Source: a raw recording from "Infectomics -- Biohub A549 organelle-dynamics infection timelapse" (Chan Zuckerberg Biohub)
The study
Live A549 human lung adenocarcinoma cells carrying fluorescent reporters were imaged in 3D over time on Mantis, a correlative label-free and light-sheet microscope, under three conditions: uninfected, dengue virus (MOI 5) and Zika virus (MOI 5), with 81 fields each. The collection pairs label-free and fluorescence images of cells over the course of infection.

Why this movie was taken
It is one of the Zika virus fields (MOI 5), not chosen for what it shows, so it may be uneventful. Left panel: fluorescence, green = CAAX-mScarlet (plasma membrane), magenta = H2B-IFP (nucleus). Right panel: label-free phase of the same field, one plane. No channel reports which cells are infected. 11 frames, 120 min apart, from 5 h to 25 h after infection (taking the archive's 'hours post perturbation' as the first frame); 0.260 µm per pixel. Fluorescence is a projection that may not span the cells' whole depth, shown at fixed contrast with gamma 0.7; the brightest parts can saturate. Bleaching, drift and focus are not corrected. Fields of one well can overlap, so they are not independent replicates.

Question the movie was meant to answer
What, if anything, changes in the cells' shape, plasma membrane, nuclei, number and phase texture between 5 h and 25 h after Zika virus was added?

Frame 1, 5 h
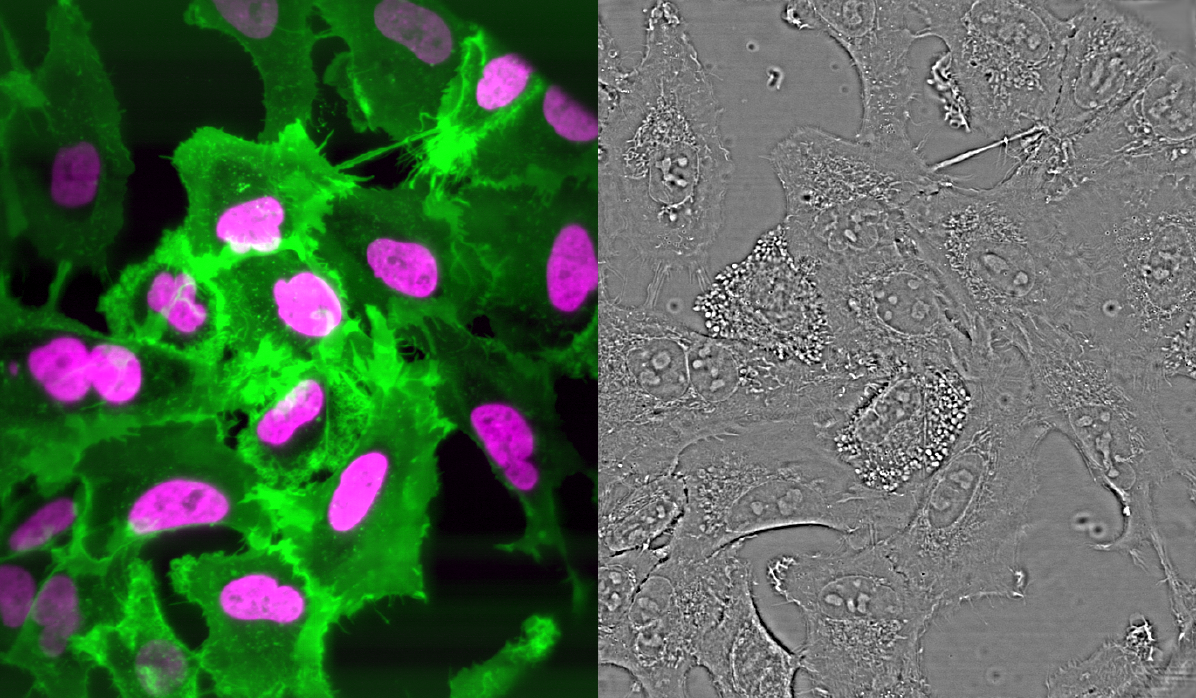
These A549 lung epithelial cells form a living, subconfluent sheet, each cell gripping the substrate while extending and withdrawing its edges. CAAX-mScarlet, a lipid-anchored reporter, marks the plasma membrane and some internal membranes; H2B-IFP marks chromatin; phase contrast comes from refractive index, revealing nucleoli and cytoplasmic granules. From other work, Zika enters by endocytosis, translates its RNA genome and builds replication compartments from ER membrane, with cell rounding, vacuolation or death usually following many hours later. The experiment asks whether such remodelling appears here by 25 h.

At 5 h most cells look healthy: they are flat and well spread, with ruffles and fine filopodia at free edges, thin processes across gaps, and interphase nuclei with clear nucleoli. No cell is evidently in mitosis or dying. Several nuclei are indented or lobed, and one touching pair may belong to a binucleate cell or recent daughters.

Two neighbouring cells differ, their cytoplasm packed with refractile granules. In one, CAAX forms a lacy mesh around the nucleus, as if the granules exclude or are outlined by membrane; they are probably lipid droplets or swollen endolysosomes. So early, this may be pre-existing stress or variation, and nothing here identifies infected cells.

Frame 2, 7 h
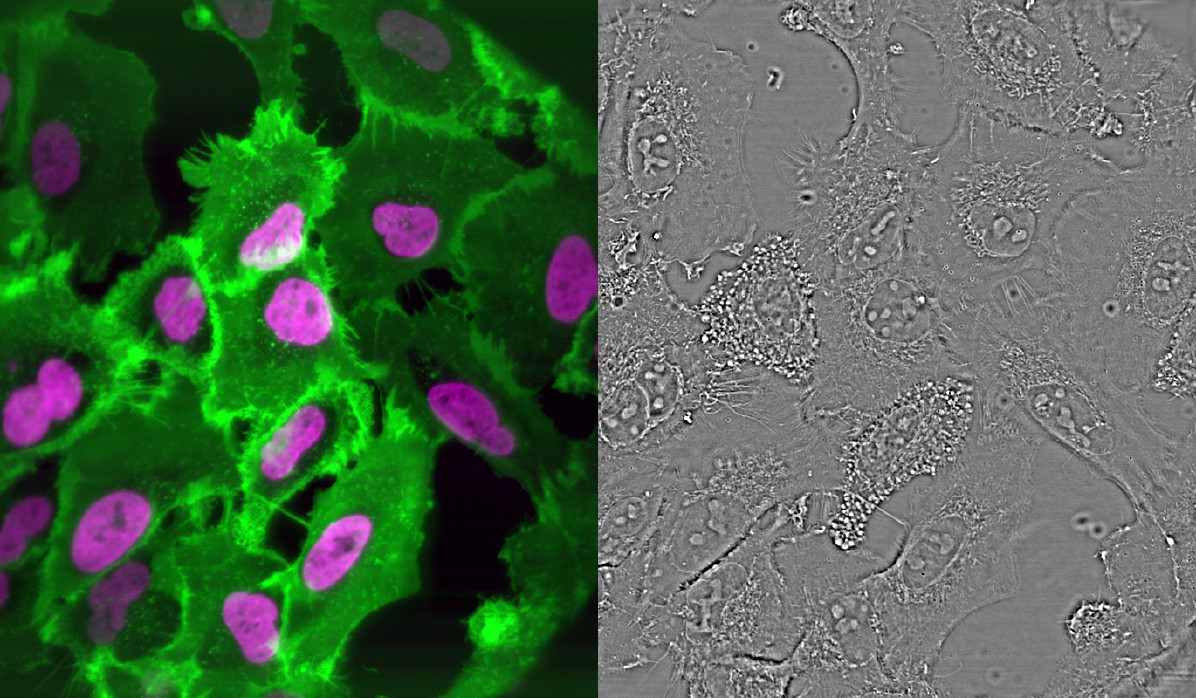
The sheet is rearranging itself through ordinary crawling and contraction, with no clear sign of virus damage. The cell below centre that had a crescent-shaped nucleus now has an oval one, and the gap beside it has largely filled as neighbours spread in. Its nucleus was probably bent by uneven cytoskeletal tension that has since relaxed. Elsewhere edges have pulled back: parallel CAAX-lined fibres bridge a new gap beside the paired nuclei, probably retraction fibres still anchored to old adhesions.

The lower granule-packed cell has narrowed and drawn its granules into a tail, while a thin membrane tether still joins it to its neighbour across an opened gap. Both granular cells remain attached with intact nuclei, so their state is persistent but not yet lethal; another lies at the right edge. The paired nuclei have moved together, which favours a binucleate cell without proving it. No mitosis or death is visible, and nothing here separates infection from normal motility.

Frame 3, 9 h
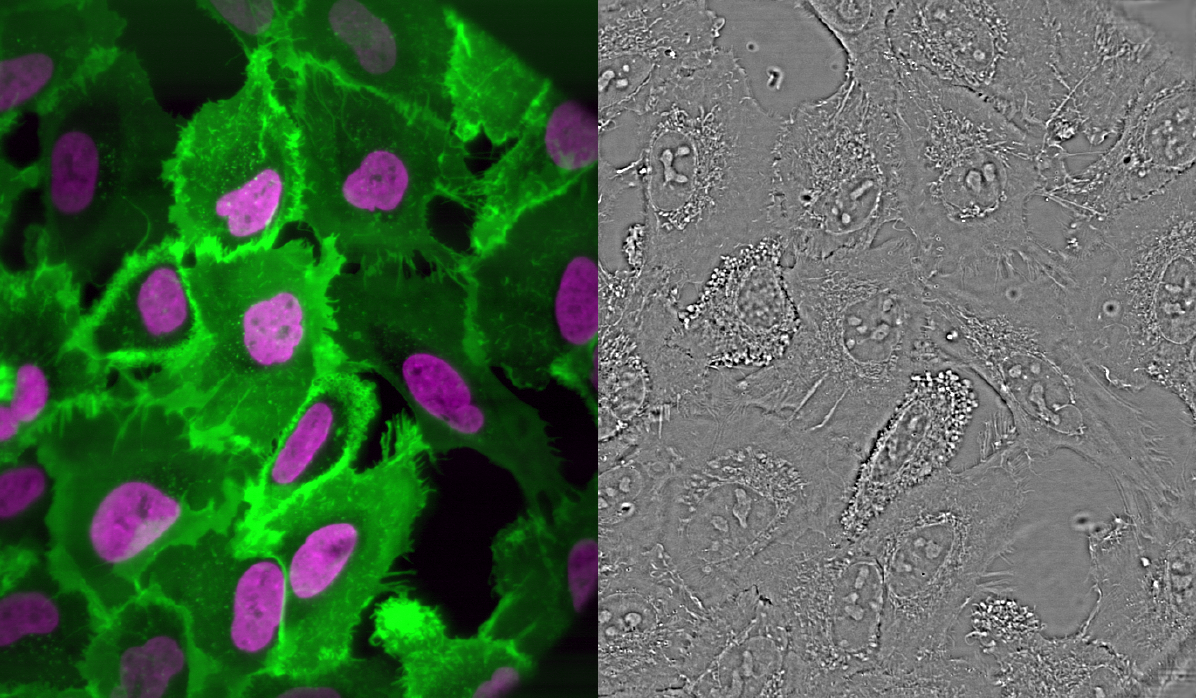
The sheet is closing several of its gaps as cells spread and re-form contacts, which argues that motility and adhesion remain intact at 9 h. The opening crossed by the membrane tether is now covered, and the two cells below it meet along a straight CAAX-bright line, probably a taut, newly extended junction. Neighbours have also largely filled the gap that held retraction fibres beside the paired nuclei.

The granular cells are going the other way. The lower one is slimmer, its nucleus drawn out along its axis, and CAAX outlines many small rings at its broad end. This suggests membrane wrapped around or pressed against separate granules, but does not settle whether they are endolysosomes or lipid droplets. The upper one has become angular, with granules crowded toward its margins. Their chromatin is not condensed or fragmented, so this looks like contraction rather than death. At the lower free edge a cell pushes a lamella into the open space, tipped by a compact, granular, CAAX-rich mass. That mass has capped the same lamella since 5 h and advanced with it, and it holds no nucleus, so it is probably a thick ruffling lobe and not a dead cell. Infection remains unproven.

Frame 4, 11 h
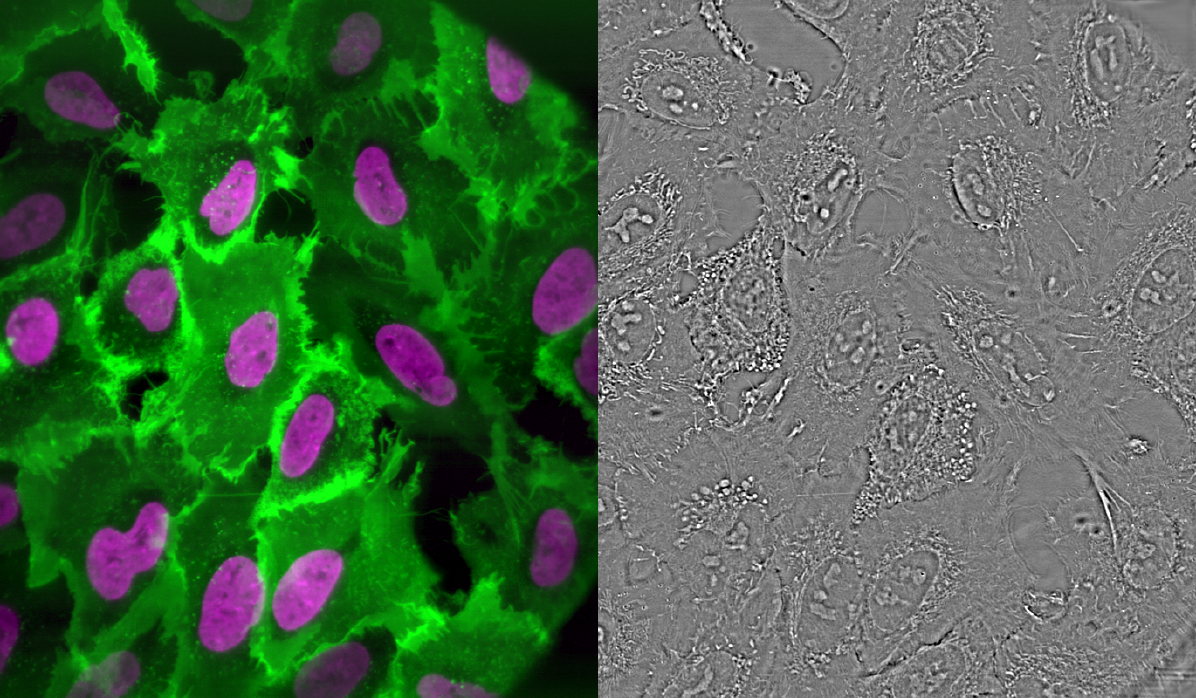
The granular cells are re-spreading, so their earlier narrowing was reversible contraction. The lower one has broadened, its nucleus is wider, and its granules have spread out from a packed rim. CAAX now shows a looser mesh there and a broad, ruffled border. The upper one has also spread, though its nucleus is more angular. Retained adhesion and cytoskeletal control argue against imminent death, but the granules persist.

Elsewhere traction is being redistributed. The cell with the notched nucleus above them has pulled in its sides, opening gaps crossed by thin membrane fibres. In the large cell at lower left, the nucleus has bent into a deep kidney shape beside a cluster of coarse granules. Uneven cytoskeletal tension probably bends it, perhaps with organelle crowding; a Zika replication site is possible but untestable here. At the lower free edge the compact mass has flattened: its cell now reaches neighbours on both sides with a broad, CAAX-bright lamella, as expected if a ruffling lobe has re-spread to bridge the gap. No mitosis or chromatin condensation is visible.

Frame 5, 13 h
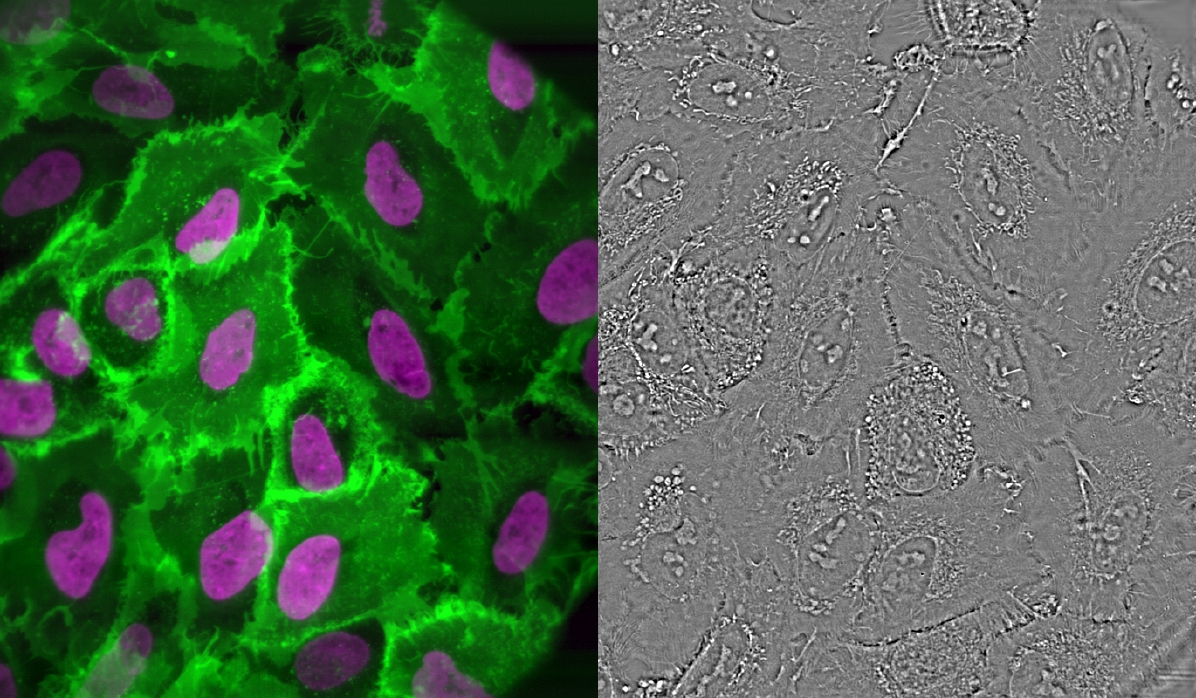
A cell at the upper edge has probably entered mitosis, the first sign of division here. Its oval interphase nucleus has been replaced by a narrow H2B bar, like a metaphase plate seen edge-on, and in phase its body is rounded and tethered by retraction fibres. Rounding could also precede death, but a compact bar fits aligned chromosomes better than pyknotic fragments. At least one cell under Zika exposure thus still appears able to cycle, though its infection status is unknown.

Elsewhere the sheet has closed most gaps, including those around the notched-nucleus cell and beside the paired nuclei. CAAX-rich lamellae now overlap parts of several nuclei, probably as neighbours crawl over or under each other. A second nucleus at the left edge matches the one beside it in size and H2B brightness, so it is probably the other member of the earlier touching pair coming back into view, now well apart from its partner.

Both granular cells remain attached, with uncondensed chromatin. The lower has become rounder, with coarse granules encircling its nucleus. The upper has drawn into a rounded body outlined by a CAAX ring, its granules less prominent, and it presses against the nucleus of the cell to its left. Their granularity still cannot be assigned to virus.

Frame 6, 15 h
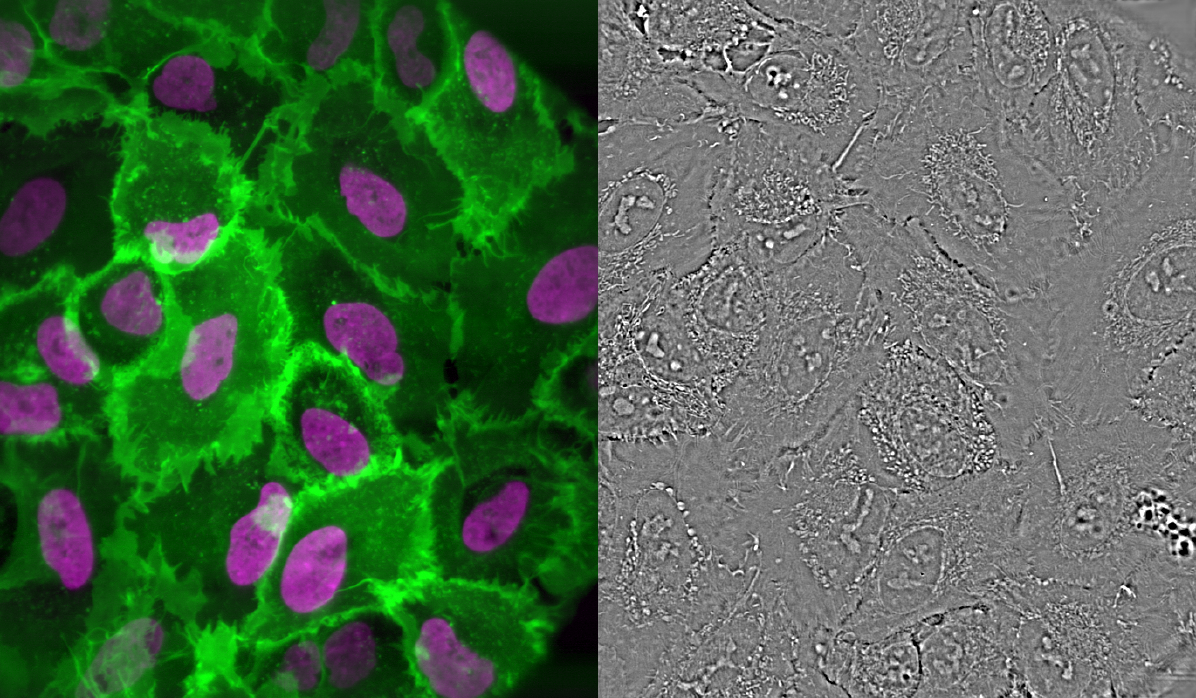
The mitosis suspected at 13 h has very probably finished: where the H2B bar stood in a rounded cell, two dim interphase nuclei now lie side by side in flattened cytoplasm, with nucleoli visible in phase. Chromosome segregation and re-spreading therefore still worked in this cell; the division itself fell between frames, and its infection status is unknown.

Nuclei elsewhere are being pushed and released. The cell with the notched nucleus has shifted it to its lower edge and bent it into a crescent around a granule cluster. Organelle crowding plus uneven traction probably causes this; Zika-remodelled ER could do the same, but is untested. In contrast, the kidney-shaped nucleus at lower left has straightened, its granules now strung alongside, so such bending is reversible.

The lower granular cell stays broad, with intact chromatin. A clump of highly refractile blobs at the right edge lacks a clear nucleus and may be dead-cell debris, but no death was seen.

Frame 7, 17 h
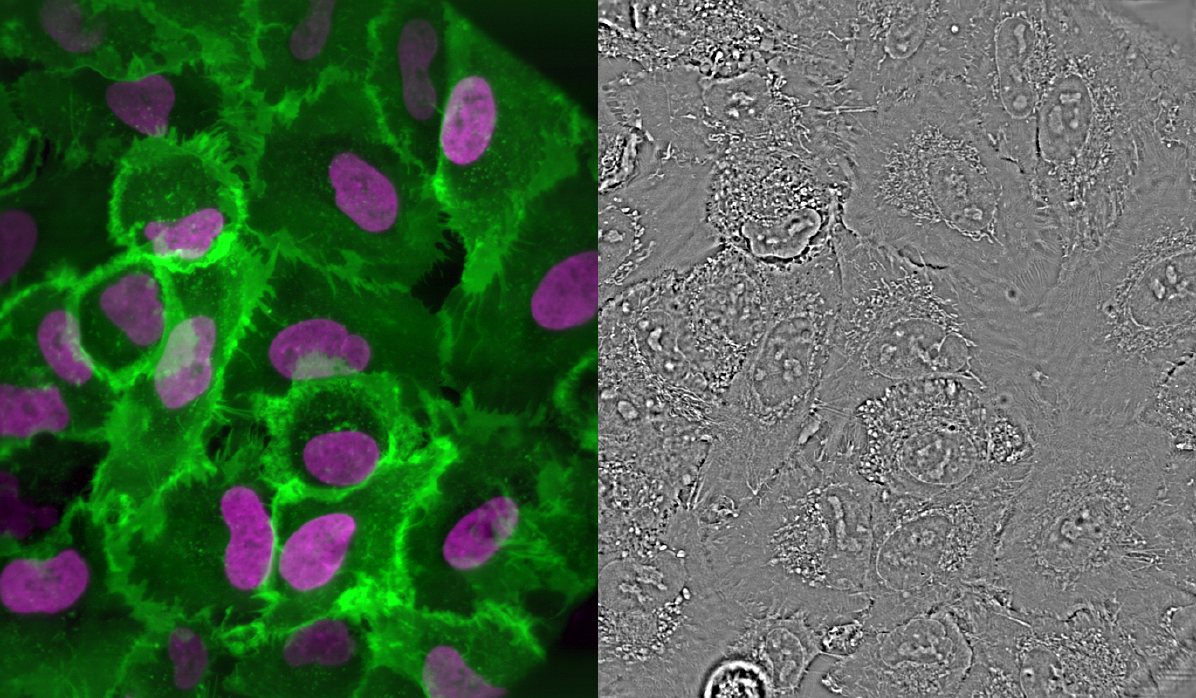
The notched-nucleus cell is contracting into a thicker, rounder body: its CAAX border has tightened into a ring of short spikes, and its granules crowd beside a nucleus pressed against the lower edge. Its chromatin is not clearly condensed, so this is probably strong cortical contraction. Early death or virus-linked stress remains possible, and whether it re-spreads will be informative.

The lower granular cell's nucleus has become rounder, while a granule-rich, CAAX-meshed lobe bulges from its side. The large neighbour to its left has withdrawn its broad lamella into a narrower shape, opening a fibre-crossed gap. The left nucleus of the pair below has lost its narrow protrusion, again showing that such deformation is reversible.

The refractile clump at the right edge has gone, favouring loose debris. A bright round body at the lower edge has no clear matching H2B signal, so it may be a dead cell or one rounded above the projected depth. No mitosis is visible.

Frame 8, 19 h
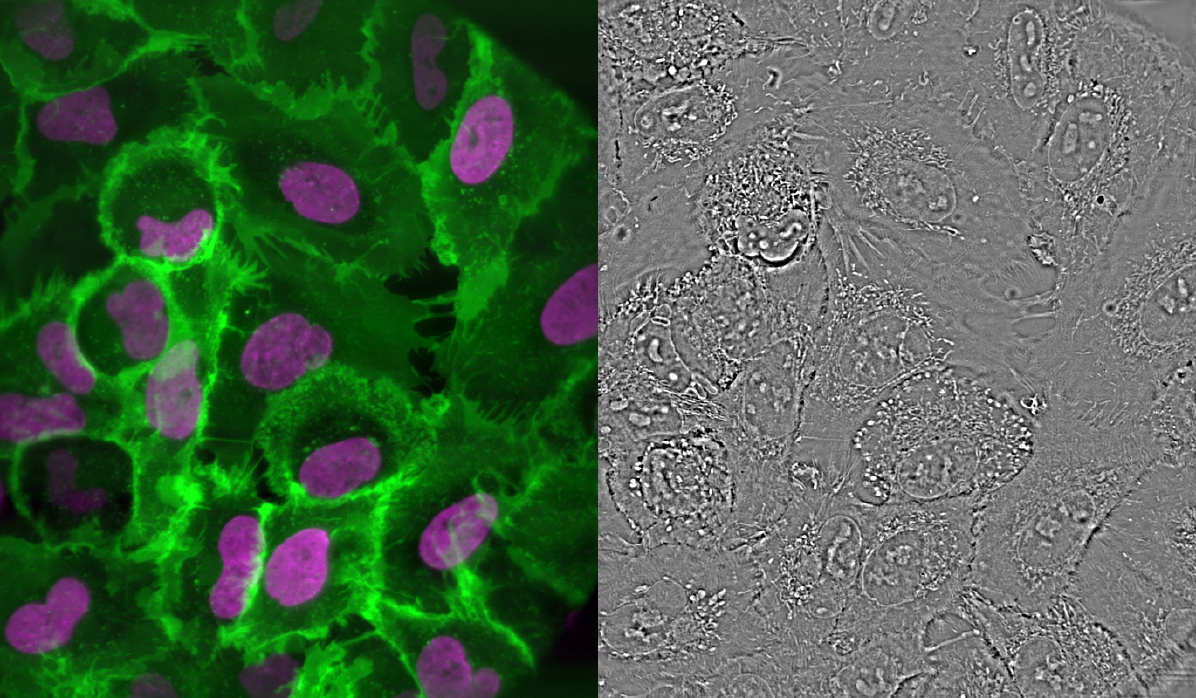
The lower granular cell is re-spreading again: its side lobe has merged into a broad lamella, its nucleus is elongated, and its granules have dispersed into discrete round bodies toward the rim, amid a fan of CAAX mesh. This second spreading after contraction shows adhesion and cytoskeletal control persisting despite the granules, whose well-separated, round form fits lipid droplets or swollen endolysosomes.

The notched-nucleus cell has not re-spread. Its CAAX ring persists and its nucleus is more sharply indented beneath dense granules, so the contraction is sustained, though without clear chromatin fragmentation. Two other compact cells lie below it. The former upper granular cell stays rounded inside its own CAAX ring, its nucleus intact, and keeps the nucleus of its left neighbour pressed into a crescent. Near the left edge, another cell now has a smooth CAAX border, coarse phase texture and a dim, bent nucleus; it probably moved inward while rounding. Crowding, stress or infection could explain this rounding, but none is established.

More retraction fibres span the widening gap right of centre, so neighbours are pulling apart while still anchored. The round body at the lower edge has left view; its fate is unknown. No mitosis is visible.

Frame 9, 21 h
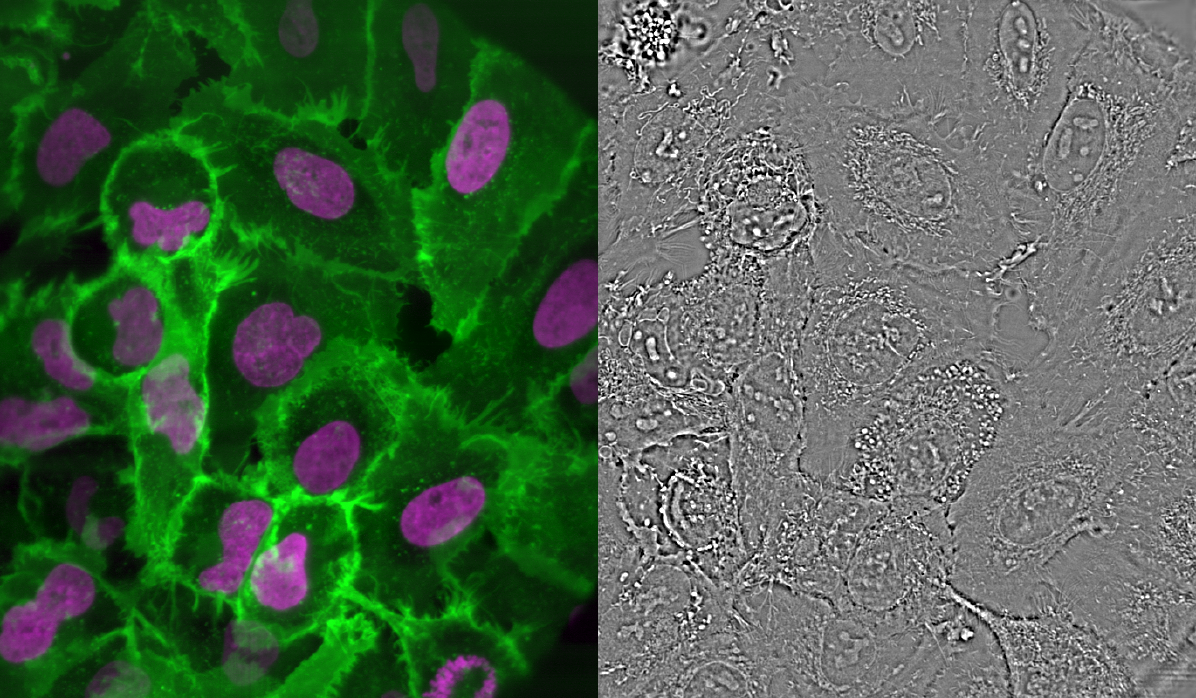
The first probable death appears at the upper-left corner. The granule-filled cell there has collapsed into a tight ball of refractile blobs, its oval nucleus is gone with only a faint H2B speck nearby, and neighbours are separating beside it. Apoptotic blebbing fits best. Zika could cause this, but so could ordinary turnover.

The compact cell near the left edge has lost its smooth CAAX ring beneath coarse, swirling phase texture. Its dim H2B still forms one continuous, C-shaped nucleus, partly covered by a neighbour's lamella, so it is strongly bent but not fragmenting. The notched-nucleus cell likewise keeps its ring without clear fragmentation, so sustained contraction has not become death in either.

At the lower edge, a smooth nucleus now has bright, serrated chromatin around a darker centre. This may be early mitosis, with chromosomes arranged around the rim; marginated chromatin in a dying cell is the alternative.

The lower granular cell has contracted again, packing its granules beside an intact nucleus. The gap right of centre remains about as large, but its crossing fibres have gone, so the cells there have released their old anchors while sheet motility continues.

